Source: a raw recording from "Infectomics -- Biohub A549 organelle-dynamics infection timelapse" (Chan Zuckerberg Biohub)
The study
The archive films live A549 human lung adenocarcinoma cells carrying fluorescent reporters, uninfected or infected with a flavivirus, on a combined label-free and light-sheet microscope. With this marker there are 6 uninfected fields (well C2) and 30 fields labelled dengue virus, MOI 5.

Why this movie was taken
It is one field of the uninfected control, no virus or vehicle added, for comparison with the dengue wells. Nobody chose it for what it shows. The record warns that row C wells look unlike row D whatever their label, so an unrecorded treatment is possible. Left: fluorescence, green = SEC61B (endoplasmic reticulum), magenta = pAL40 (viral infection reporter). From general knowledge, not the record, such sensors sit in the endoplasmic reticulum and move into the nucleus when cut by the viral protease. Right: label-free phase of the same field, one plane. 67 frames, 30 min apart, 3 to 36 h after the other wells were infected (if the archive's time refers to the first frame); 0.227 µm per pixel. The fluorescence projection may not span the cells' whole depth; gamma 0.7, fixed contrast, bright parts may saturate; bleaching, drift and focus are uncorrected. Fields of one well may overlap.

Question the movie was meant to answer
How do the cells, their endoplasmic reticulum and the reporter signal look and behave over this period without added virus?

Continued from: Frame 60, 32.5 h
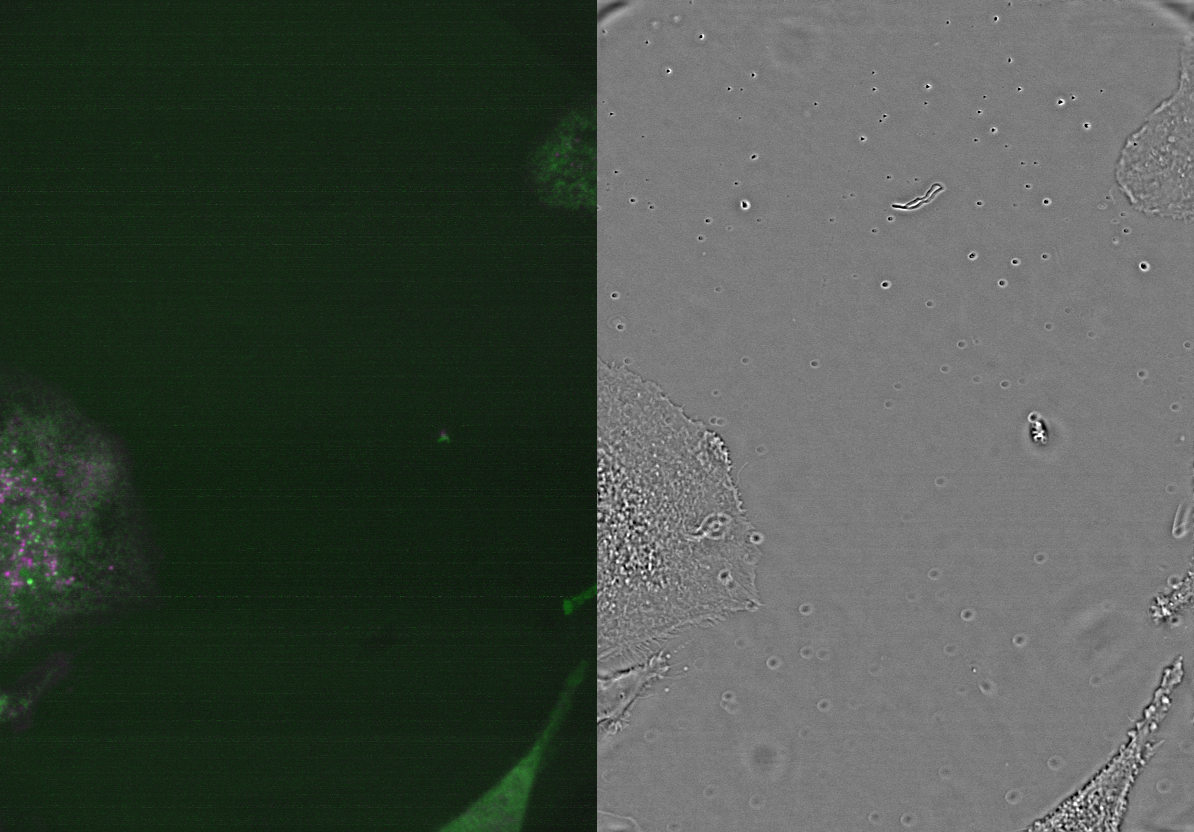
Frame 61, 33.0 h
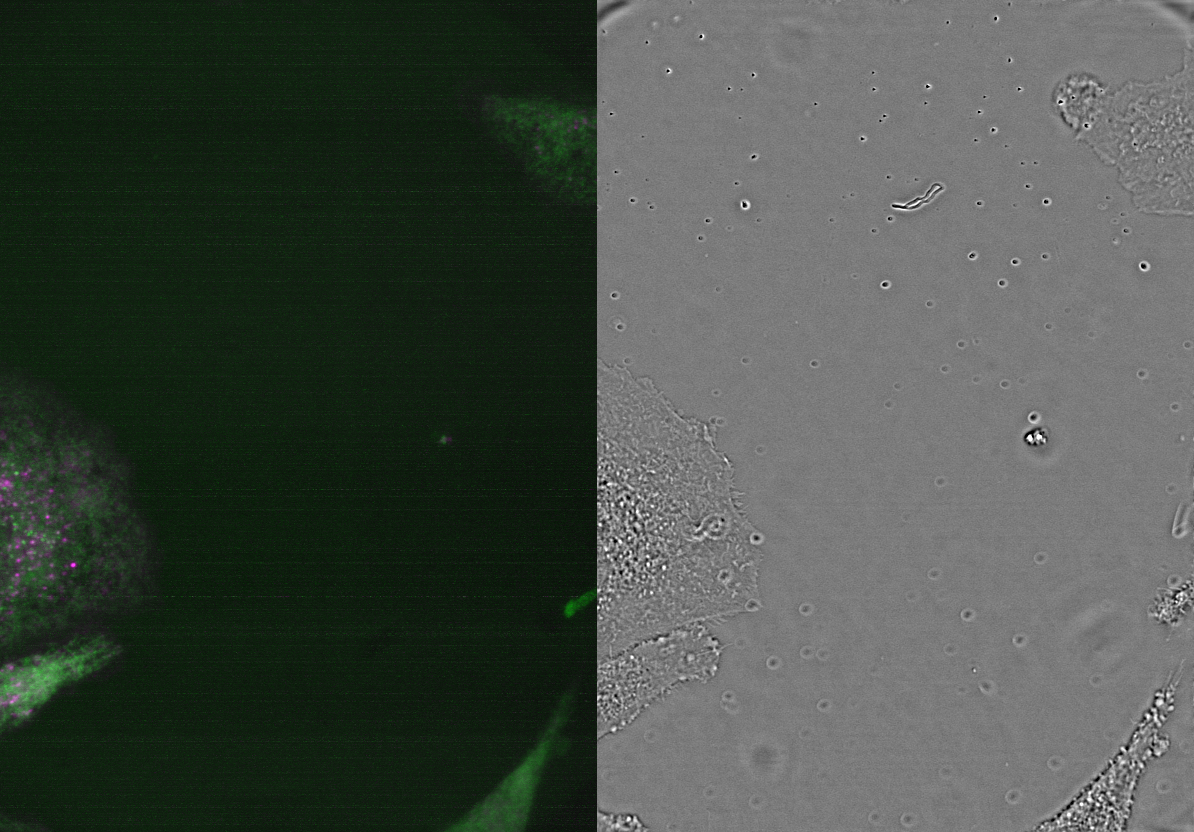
The brighter cell below the left cell, probably one daughter of it, has rebuilt the process along the former track. Its tip advances roughly 10 µm in half an hour, and SEC61B-labelled ER now fills it almost to the end as fine strands running lengthwise. At 32.5 h most of that process was ER-poor haze, so membrane and cytoplasm led and ER caught up, probably by extending along microtubules. Its cytoplasm is densely granular and small beads line its lower margin, as in a daughter seen respreading elsewhere in this well. At the same time a second granular, bead-fringed lobe enters at the bottom of the field on the same side, perhaps the sister, though another cell would look the same. pAL40 puncta enter the base too. The strong SEC61B makes the same lineage likelier than a different neighbour.

The upper-right cell also thrusts about 12 µm onto open substrate, tipped by a thick, granular ruffle. SEC61B thins out into faint pAL40-channel haze there, again fitting protrusion ahead of ER.

The left cell holds its reach while its upper ruffle flattens; its puncta are more dispersed, fitting transport or a focus change. The lower-right arm narrows, and ER draws back several micrometres from its tip, leaving thin spikes. No nuclear reporter is recognisable.

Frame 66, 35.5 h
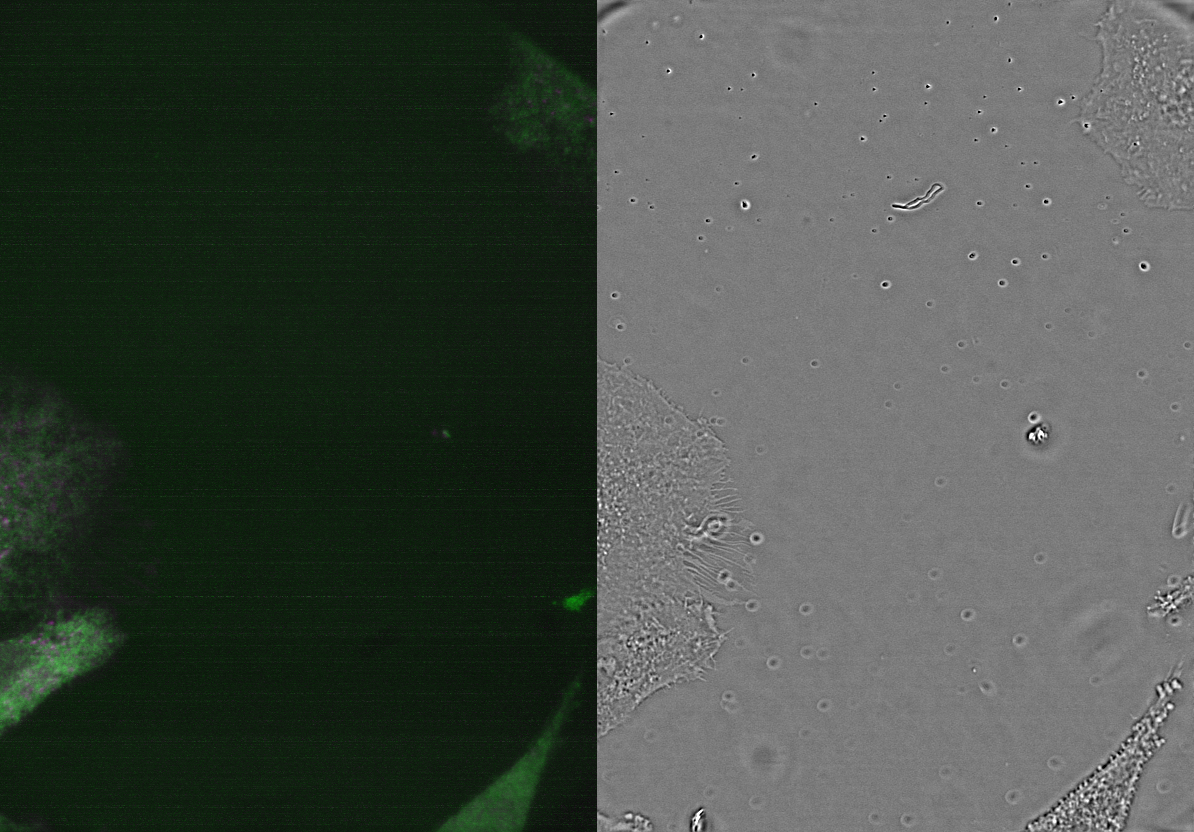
The left cell holds its front until 35.0 h, then gives way along its lower half within half an hour, probably as contractile tension exceeds adhesion there. The edge pulls back roughly 8-14 µm by 35.5 h, leaving a comb of parallel retraction fibres with only faint haze, while SEC61B-labelled ER withdraws. A thin ruffle at 34.0 h had added no lasting reach. Granules and pAL40 puncta both thin out, favouring organelles moving back out of view over bleaching alone.

The brighter cell below stops advancing and broadens. ER fills its blunt tip by 34.0 h, completing the lag seen at 32.5 h, and the phase boundary with the left cell blurs, suggesting overlap. An oval SEC61B-poor zone at its inner end, first hinted at 34.0-34.5 h and clearer by 35.0-35.5 h, is probably the nuclear edge; pAL40 haze inside it is weaker than in the cytoplasm.

The upper-right cell abandons its thrust by 34.0 h, then spreads upward into a broad, concave-edged lamella. The lower-right arm stays anchored, with beads about 1-3 µm wide on its tip.

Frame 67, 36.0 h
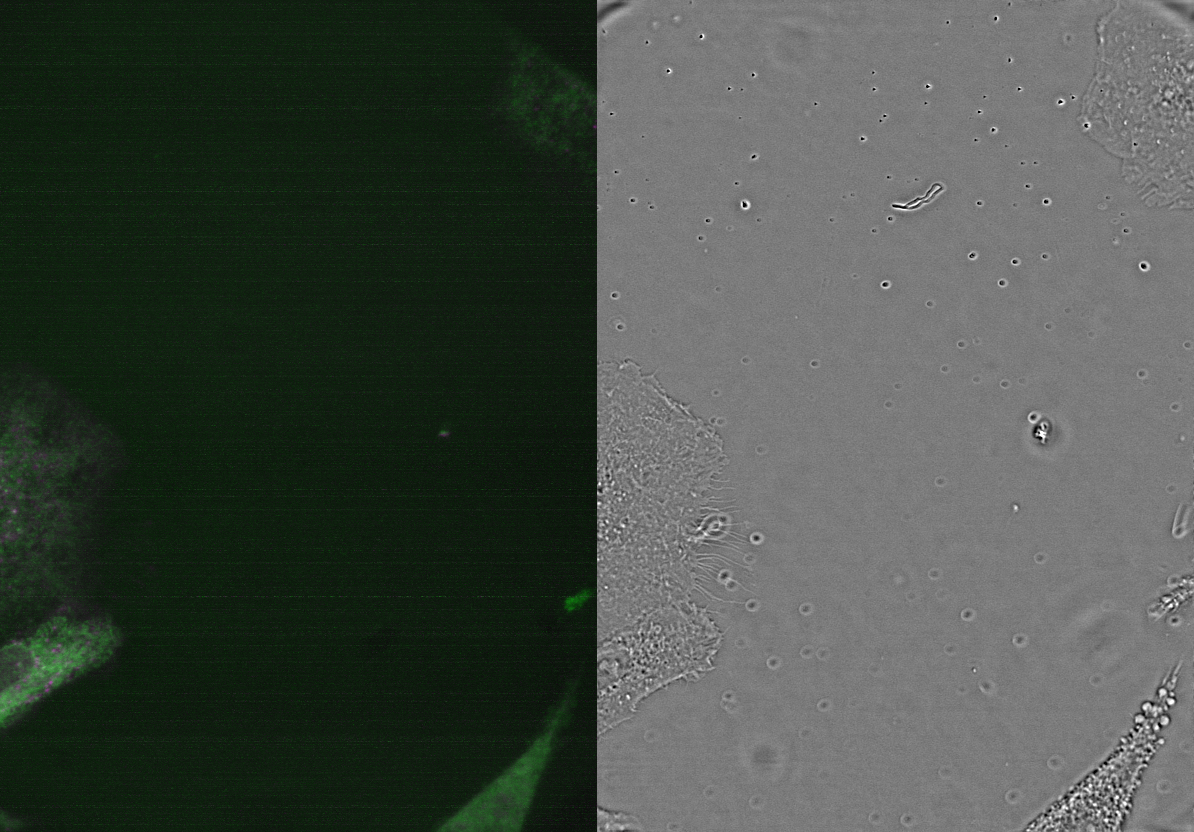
The brighter cell below the left cell now shows what is probably its nucleus. The SEC61B-poor oval suspected at 35.0-35.5 h has moved further into view and gained a sharp SEC61B-labelled rim, as expected of ER continuous with the nuclear envelope. Inside it lies only a dim haze, no stronger than in the cytoplasm, while pAL40 puncta line up beside it. With the rimmed nucleus of the lower-right cell at 12.5-15.5 h, this makes two cells without nuclear reporter enrichment. Its front holds, so the body is probably catching up with a stalled tip.

The left cell's lower front barely moves and its retraction fibres are sparser, so the fast retraction has largely ended. Small puncta reappear centrally, again favouring movement or focus over loss.

The lower-right arm still carries rounded beads near its tip, some about 2 µm wide, where SEC61B has faded. Such beads have come and gone along this arm since it respread at 8.5 h without the arm letting go, which fits blebs of a contracting cortex better than a sign of imminent tip withdrawal, though swollen vesicles remain possible. The upper-right cell largely keeps its shape.

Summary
These A549 cells live by repeated protrusion, adhesion and contraction, with the SEC61B-labelled ER reshaping to match. The left cell withdrew its pointed tip by 8.0 h, advanced 15-20 µm from 9.0 to 12.0 h, then held a lamella with fluctuating flanks. Its front collapsed about 10 µm by 19.5 h and was rebuilt by 20.5 h, failed again at 24.5 h, widened by 27.5 h, and retracted its lower half at 35.0-35.5 h. Many ruffles brought no lasting gain, probably because they failed to form stable adhesions.

Two cells probably divided just out of view. The lower-right cell withdrew at 7.5-8.0 h and respread, granular and bleb-fringed, along its fibres by 8.5 h. A brighter cell that joined the left cell from 25.0 h rounded away at 32.0 h and respread at 32.5-33.0 h. A division seen in full in another field of this well runs through the same steps in the same time. No death was seen in view.

ER followed most advances but stopped short of thin rims. pAL40 stayed mainly punctate, its puncta coming and going with cell bodies; other fields of the well lose most puncta over the movie, so bleaching or clearance may add to this.

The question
The movie answers partly. Without added virus, the cells stayed motile and mostly attached, and their ER remained a mesh or a dense fill, without progressive collapse. SEC61B brightness differed strongly between cells. Dimming over the first hours also occurs in other wells, infected ones included, so it is probably bleaching or illumination, and abrupt background steps at 9.0, 18.0 and 33.0 h are not biology.

pAL40 showed puncta and faint haze, with no nuclear enrichment. Two ER-rimmed nuclei, in the lower-right cell at 12.5-15.5 h and the brighter cell at 36.0 h, held haze equal to or below the cytoplasm's; partial nuclei at 3.0 h and 29.5-31.5 h agree. By contrast, nuclei in a dengue field of well D3 became several times brighter by 22.5 h, so translocation would have been recognisable. Sampled frames of a row C field labelled dengue (well C3) showed no such nuclear rise, so the doubt about row C remains. This field holds only a few partial cells and cannot by itself show what dengue changes.

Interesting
1. Cells re-extended over their own retraction fibres within about half an hour to an hour (8.0-8.5 h, 19.5-20.5 h and 32.0-33.0 h). Fibres are known to guide daughters after mitosis [PMC7614879]; the left cell did the same without dividing. The retracing is clear, the two divisions probable, the guidance inferred. Image DNA, actin and paxillin every minute, and cut the fibres with a laser before regrowth.

2. ER lagged behind one returning process: it was mostly ER-poor at 32.5 h and nearly filled at 33.0 h. ER may enter along microtubules after actin builds the front, or be held back as a cell leaves mitosis. I am moderately sure of the lag, though thin ER could be missed. Add a membrane dye and a microtubule marker, apply low-dose nocodazole, and compare dividing with non-dividing cells.

3. The lower-right arm turned granular and beaded abruptly on respreading at 8.5 h, then grew more granular until about 28 h. Beads of 1-3 µm came and went, fitting blebs. Cells in other fields, including dengue wells C3 and D3, also grew more granular, so time in culture or light exposure may contribute, rather than something special to this cell. Lipid droplets, lysosomes or vacuoles are possible contents. Stain for lipid, lysosomes and membrane, and compare cells imaged rarely with cells imaged often.

